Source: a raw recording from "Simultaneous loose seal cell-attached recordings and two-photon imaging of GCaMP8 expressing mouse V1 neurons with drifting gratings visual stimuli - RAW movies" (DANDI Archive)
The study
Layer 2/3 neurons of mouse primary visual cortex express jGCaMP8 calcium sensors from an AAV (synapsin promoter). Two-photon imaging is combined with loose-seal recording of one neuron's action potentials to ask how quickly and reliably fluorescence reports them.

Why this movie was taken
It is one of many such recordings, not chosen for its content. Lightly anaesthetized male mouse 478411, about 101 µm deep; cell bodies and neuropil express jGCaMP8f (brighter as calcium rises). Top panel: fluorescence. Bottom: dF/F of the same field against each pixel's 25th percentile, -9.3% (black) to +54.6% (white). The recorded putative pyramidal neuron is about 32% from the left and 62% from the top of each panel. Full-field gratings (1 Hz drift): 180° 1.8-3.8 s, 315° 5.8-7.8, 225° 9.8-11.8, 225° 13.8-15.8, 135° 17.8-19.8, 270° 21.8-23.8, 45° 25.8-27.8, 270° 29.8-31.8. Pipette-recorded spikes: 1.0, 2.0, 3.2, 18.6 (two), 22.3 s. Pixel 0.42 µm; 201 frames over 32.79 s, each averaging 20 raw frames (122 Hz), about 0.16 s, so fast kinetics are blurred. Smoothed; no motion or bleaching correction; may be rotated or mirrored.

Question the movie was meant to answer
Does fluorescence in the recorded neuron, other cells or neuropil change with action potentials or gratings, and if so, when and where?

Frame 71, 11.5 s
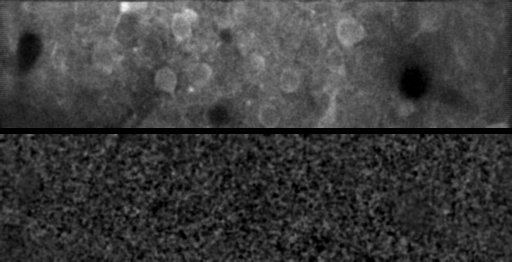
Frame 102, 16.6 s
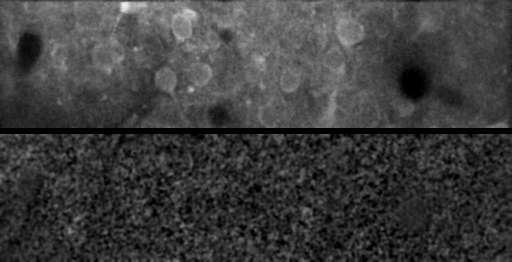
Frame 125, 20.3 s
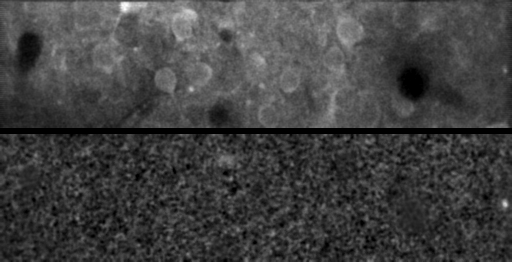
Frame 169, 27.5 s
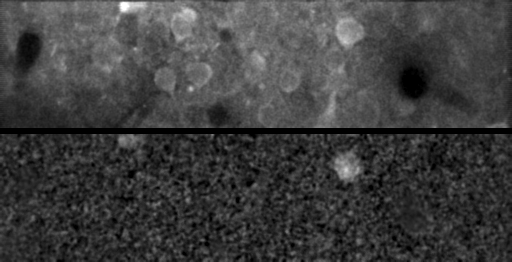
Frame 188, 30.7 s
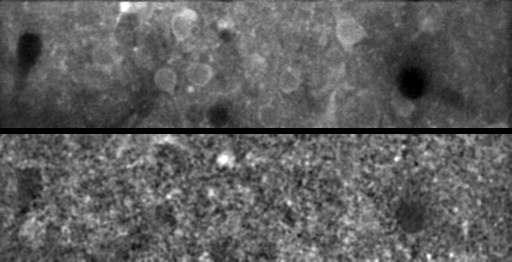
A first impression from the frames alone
A single bouton- or spine-sized site that seems to fire mainly when gratings are off or ending. Seen in frames: what looks like the same micron-scale site flashes at 9.3 s (slightly elongated, as if part of a process), 12.1 s and 31.8 s, and the notes record it again at 32.5 s. It is visible in raw fluorescence as well as dF/F. These times fall between gratings or within about 0.3 s of an offset, when neuropil is low or only slightly raised. The site does not stand out in the sampled frames at the peaks of the strong grating responses. The notes mention only the last two flashes. Inference: it could be an axonal bouton of an off-responsive or spontaneously active neuron, one suppressed by gratings, or a spine receiving such input. This would be activity opposite in sign to the surrounding neuropil. Four events are few, and only some frames were viewed.

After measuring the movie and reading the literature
A flickering synapse-sized spot, timing unproven
A spot about two micrometres wide in mouse visual cortex really does flash again and again at a fixed place, but 4 of its 11 flashes came while stripes were drifting, the brightest just as they began, and half a minute is too short to say whether stripes affect it.

The cortex in this movie is packed with labelled axons and dendrites, and most of what brightens in it brightens when a grating drifts. The first reader picked out one tiny spot that seemed to do the opposite. I asked whether the spot is real and whether its timing is.

The spot is real. It is a faint bright point at rest and flashes at one position with about 1 px of scatter; the averaged flash is 2.1 by 1.7 µm, the scale of a bouton or spine. There are 11 clear events in 32.8 s, where 400 random discs averaged 0.155 and never exceeded four. Each has a graded spot profile and 9 of 11 leave a tail in the next frame. Averaging 20 raw frames hides their kinetics, and a single raw frame could not be inspected, but it could not place 11 flashes on one resting structure.

The timing claim is not established. The reader saw four of the 11 events because frames were sampled. The biggest comes 0.17 s after a 270° grating starts, and the second 270° trial opens with one too. Four of 11 events occur in gratings, which fill 49% of the time: p = 0.30, or 0.13-0.34 by shifting the stimulus in time. This is weak evidence either way: the rate ratio is 0.60 with an interval of 0.13-2.4, and a twofold suppression would be caught 26% of the time. Near-silence in gratings is disfavoured.

Some measurements favour the reader. The mean residual is lower in gratings (p = 0.005), p = 0.025 with the fitted neuropil coefficient of 0.78, but 0.12 at 0.7 and reversed with none. Only 2 of 11 events come late in gratings (p = 0.06-0.09, post hoc). It is the least grating-driven of 12 recurrent sites here. On the other side, small events are harder to detect in gratings (43% against 73%), which would fake an off-bias.

Bouton or spine, parent neuron and cause are untested; no partner site or link to the recorded neuron's spikes was found. Recurring micro-sites were found in all five other movies, but no site in the four usable ones survives correction, though movie 830 leans towards suppression. The same site cannot be followed.

Such a site would not be a new kind. Imaging of 40,008 thalamic boutons in mouse V1 found about half unresponsive to any displayed stimulus and a few suppressed by contrast (PMC8572142). The source paper analyses somata; I found no such spot in the passages read. The decisive test is this cell's remaining movies at 122 Hz.

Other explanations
1. Partly grating-suppressed or offset-responsive site. For: 7 of 11 events outside gratings; 0.16/s late in gratings against 0.32/s late in gaps, 0.51/s just after onset and 0.70/s just after offset, from 2-4 events each; mean on-minus-off residual -0.0245, shift p = 0.005, max-statistic p = 0.01 over 12 sites. Against: that residual depends on the neuropil coefficient, p = 0.005 at 1, 0.015-0.025 at 0.78-0.8, 0.12 at 0.7, 0.56 at 0.5, and reversed sign at 0-0.5; the coefficient fitted on event-free frames, 0.78, does give p = 0.025. At coefficient 1, event-free frames alone show -0.0167. Event counts are not significant at any coefficient. Onset events contradict pure suppression. About 30%.
2. Detector bias hiding events in gratings. Injected events of 0.20 are found 43% of the time in gratings and 73% in gaps; from 0.25 the rates match (96 and 97%). It would favour the reader's claim artificially.
3. Direction-tuned site preferring 270°. For: an event 0.17-0.20 s after 2 of 2 270° onsets and one a cycle later in one trial. Against: the 270° pair correlation (0.84) is matched by 315° with 270° (0.86); two trials. About 15%, may coexist with the others.
4. Motion, noise or detector glitch. Opposed by fixed position, resting brightness, graded spot profile, no relation to shift, and tails in 9 of 11 events. Single raw frames were not available. About 3%.

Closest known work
PMC8572142 (opened by keyword), the nearest: calcium imaging of 40,008 putative thalamic boutons in mouse V1, 50-400 µm deep; 19,967 responded to at least one displayed stimulus, so about half did not, and a small number were suppressed-by-contrast (data not shown). Same: single boutons in V1, full-field drifting gratings including 1 Hz, grating-neutral and suppressed boutons. Different: identified thalamic axons and many trials; here the virus was injected in V1, so mostly local neurons are labelled (inference), with eight trials. What is left as new: only that one unidentified site of probably local origin does something similar.
PMC8918919 (opened by keyword): lateral posterior thalamus boutons in V1 under gratings, ring subtraction at coefficient 1.0 and a responsiveness criterion. Different axons; off-type boutons not found in the passages read.
PMC5519560 (opened by keyword): grating responses of pooled layer 2/3 neuropil, reliable even in 11 µm² patches; no single micro-sites found in the passages read.
PMC4811935 (opened; no match for 'suppressed').
PMC4712148 and PMC10849505: abstracts only, not opened.

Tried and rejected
Partner sites of the same axon: none above a shifted null. Coupling to the recorded neuron's spikes: none. Locking to the 1 Hz drift: phases scatter from 0.01 to 0.82. 270° tuning: not separable from a shared onset transient. On-off residual as proof of suppression: depends on the neuropil coefficient. Binomial test against the field's on-fraction (p = 0.0005): favours an unusual site, but not used as proof, because the field's events are not independent and noise minima also fall mainly in gratings (88%). Per-site suppression in other movies: none survives the max-statistic test. Movie 812 set aside for motion.

